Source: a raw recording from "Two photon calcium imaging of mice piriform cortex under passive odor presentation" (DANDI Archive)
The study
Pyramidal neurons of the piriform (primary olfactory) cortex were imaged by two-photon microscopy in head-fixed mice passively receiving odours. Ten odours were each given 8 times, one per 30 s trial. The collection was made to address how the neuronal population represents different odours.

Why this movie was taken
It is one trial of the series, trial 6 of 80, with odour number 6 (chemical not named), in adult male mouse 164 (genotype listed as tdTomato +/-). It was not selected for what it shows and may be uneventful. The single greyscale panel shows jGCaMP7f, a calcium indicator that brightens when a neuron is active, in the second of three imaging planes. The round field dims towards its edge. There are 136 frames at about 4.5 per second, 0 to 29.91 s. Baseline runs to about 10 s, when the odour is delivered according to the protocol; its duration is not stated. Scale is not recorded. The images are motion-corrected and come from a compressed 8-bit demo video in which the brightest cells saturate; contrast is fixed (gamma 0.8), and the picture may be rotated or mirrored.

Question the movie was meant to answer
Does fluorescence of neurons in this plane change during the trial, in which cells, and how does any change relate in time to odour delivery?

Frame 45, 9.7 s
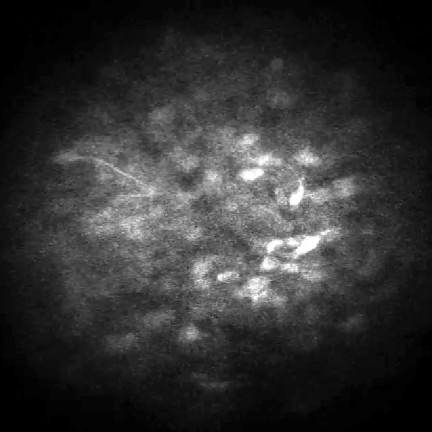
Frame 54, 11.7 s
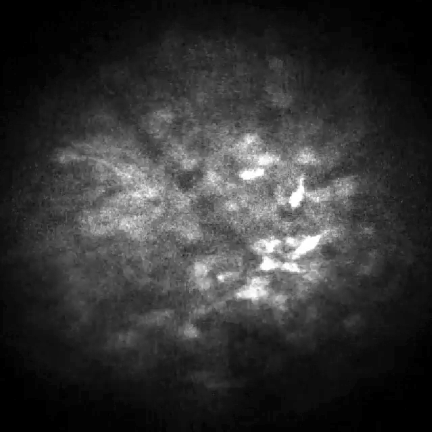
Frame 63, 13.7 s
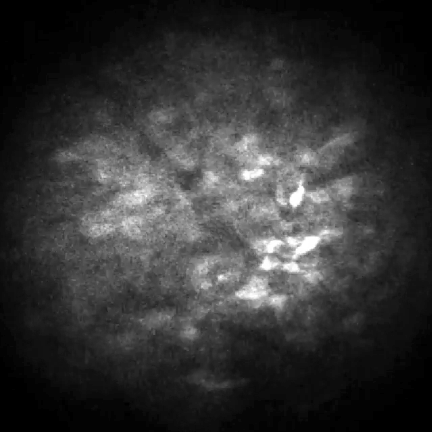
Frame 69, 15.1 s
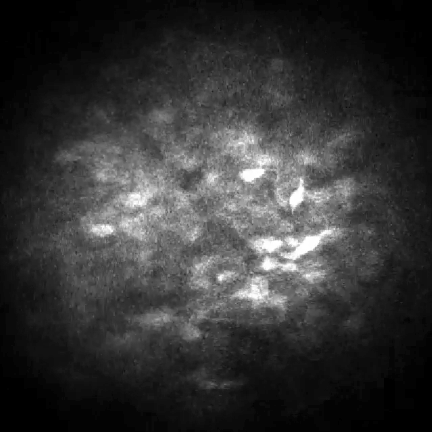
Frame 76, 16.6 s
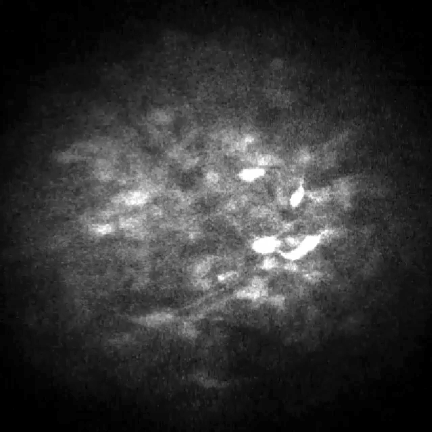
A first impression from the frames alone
One soma is steady for 10 s, then steps up twice after nominal odour delivery. Seen: this cell is a steady arc-like profile through the baseline. It rises at about 10.4 to 11.3 s, plateaus, and rises again at about 14.6 to 16.0 s until the arc fills into a compact saturated soma. Smaller neighbours directly below do not follow the second step. Inference: the first step is the best single-cell candidate for an odour 6 response, and the second could be an odour-offset response or recurrent after-activity. Filling of the dim centre could be saturation, calcium reaching the nucleus, or a small axial shift. A third rise near 28 s without an odour onset lowers confidence in the cause.

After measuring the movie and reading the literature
One stepping cell is at least two sources
What looked like one mouse smell-cortex cell brightening in steps is, in this single recording, at least two touching bright sources: a crescent that lit up two to three seconds before the odour, and an oval that lit up just after it and again at 15 and 28 seconds, so its link to the odour is untested.

Said first: the test that matters for the biology, repeats of odour 6 against other odours with known valve times, could not be run. One trial was available.

The first reader saw a single arc-shaped cell, steady before the odour, that brightened at about 10.4-11.3 s and again at 14.6-16 s until the arc filled. The two late brightenings are real; the single steady cell is not.

Window averages show two touching structures, a faint oval and a crescent on its right. The crescent lights at 7.3-7.8 s, two to three seconds before nominal delivery. At that moment the unclipped oval changes by only 2.6 units, where a single source would give about 33. The oval starts to rise at 10.63 s, again at 15.07 s, and a third time at 28.36 s, in 80, 80 and 77 of its 80 pixels. The crescent's unclipped right half falls slightly at the first and third of these rises. So at least two sources differ at three of four events.

The fourth event counts against a tidy story. At 15.1 s unclipped crescent pixels also brighten (+24.6), the lower-right neighbour rises in the same frame, and the maps of the 10.6 and 15.1 s events barely agree on unclipped pixels (+0.08, a set that excludes most of the oval). A further source or a shared input may join then. Whether the two sources are two neurons or a soma and a process is inference.

Could the recording have made this? Eight-bit clipping explains the compact white look and hides later amplitudes: 84% of oval samples are clipped at 15.8-17.5 s. It cannot make the first two onsets, which begin below clipping. Lateral motion is under 0.3 px and neuropil nearly flat. Video compression and duplicated frames do not coincide with the onsets. Slow axial drift remains possible, since structural similarity declines through the trial. Averaging only served display; onsets come from single frames.

Is it odour-evoked? A latency near 0.6 s fits. But crescent and lower-left neighbour began rising before 10 s, the oval rises again at 28.4 s, and up-steps across the field are no commoner after 10 s than expected (5 against 6.1 at 10-12 s). That count finds injected 20-unit steps at 102 of 115 sites but 10-unit steps at only 16, so small or sparse responses remain possible. Evoked and spontaneous are about equal. Offset cannot be argued without an odour duration.

The nearest opened paper, PMC8815790, already describes neighbours contaminating a neuron's trace; piriform onset and offset responses are also in print. Nothing new is left beyond this example: a region drawn round this 'cell' would mix a pre-odour event with post-odour ones.

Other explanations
1. One cell whose arc-shaped cytoplasm fills. For: both parts brighten at 15.1 s. Against: at 7.5 s the unclipped oval changes 2.6 units where about 33 is predicted; opposite signs at 10.6 and 28.4 s. A separately active compartment of the same neuron is harder to exclude. Together about 0.1 for one uniform cell.
2. Focus shift or axial drift. For: structure correlation outside the cluster falls from 0.94 to 0.82 and does not recover; two structures rise in the same frame at 15.07 s. Against: lateral shift under 0.3 px, neuropil nearly flat, lower-left neighbour does not follow, slow decline, oval alone at 28.4 s. There is no depth measure, so slow drift is not excluded; as cause of the steps about 0.07.
3. Odour-offset response at 15.1 s. For: would fit a 4-5 s odour. Against: duration not stated; 14.5-16 s has 5 up-steps against 4.6 expected, p=0.49. About 0.15.
4. Shared sniff, arousal or movement burst at 15.1 s. For: same-frame rise in (289,257) and mild diffuse brightening, 92.8 at 9.7 s to 96.4 at about 15 s; the diffuse rise begins after 10 s, so it could equally be weak odour-driven neuropil. Wheel data not available. About 0.2.
5. Saturation or compression alone. Against: steps one and two begin below clipping, in 80 of 80 oval pixels. Clipping does distort amplitudes after 15.5 s and hides most of the arc after 8 s.

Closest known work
Nearest for the finding that survives: PMC8815790 (opened at passages): neighbours and dendrites put false transients into a neuron's trace, shown by spatial profiles that do not match the cell, and NMF removes them. Same problem as arc and oval; differs as a method paper on other recordings.
PMC5438249 (opened at passages): mouse piriform calcium imaging; high trial-to-trial variability and odour information for seconds after offset. Differs: population over repeats with known odour timing.
PMC10129003 (opened at passages): posterior piriform tetrode units; 308 of 1,055 rise after odour onset, a small proportion respond to offset. Differs: trained mice, tested over trials.
PMC13066794 (opened at passages): ON and OFF ensembles in mouse olfactory bulb glomeruli and locust. Differs: bulb and insect, not piriform cells.
PMC8929928, PMC5438247: not opened.
Left as new: nothing beyond this one example.

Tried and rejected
Lateral motion: shift under 0.3 px; a first registration attempt failed on a library argument. Neuropil bleed-through: ring changes by a few units. Field-wide odour response: no excess of up-steps, with detector sensitivity measured by injection. Nuclear filling: no delayed centre before clipping. Map correlations of a check were partly inflated by clipping and were recomputed on unclipped pixels; the 10.6 v 15.1 s agreement did not survive. NMF alone was not relied on, since it splits the oval at 6 components. Duplicate frames do not create the steps. Pixel size not used: scale not recorded for the movie.

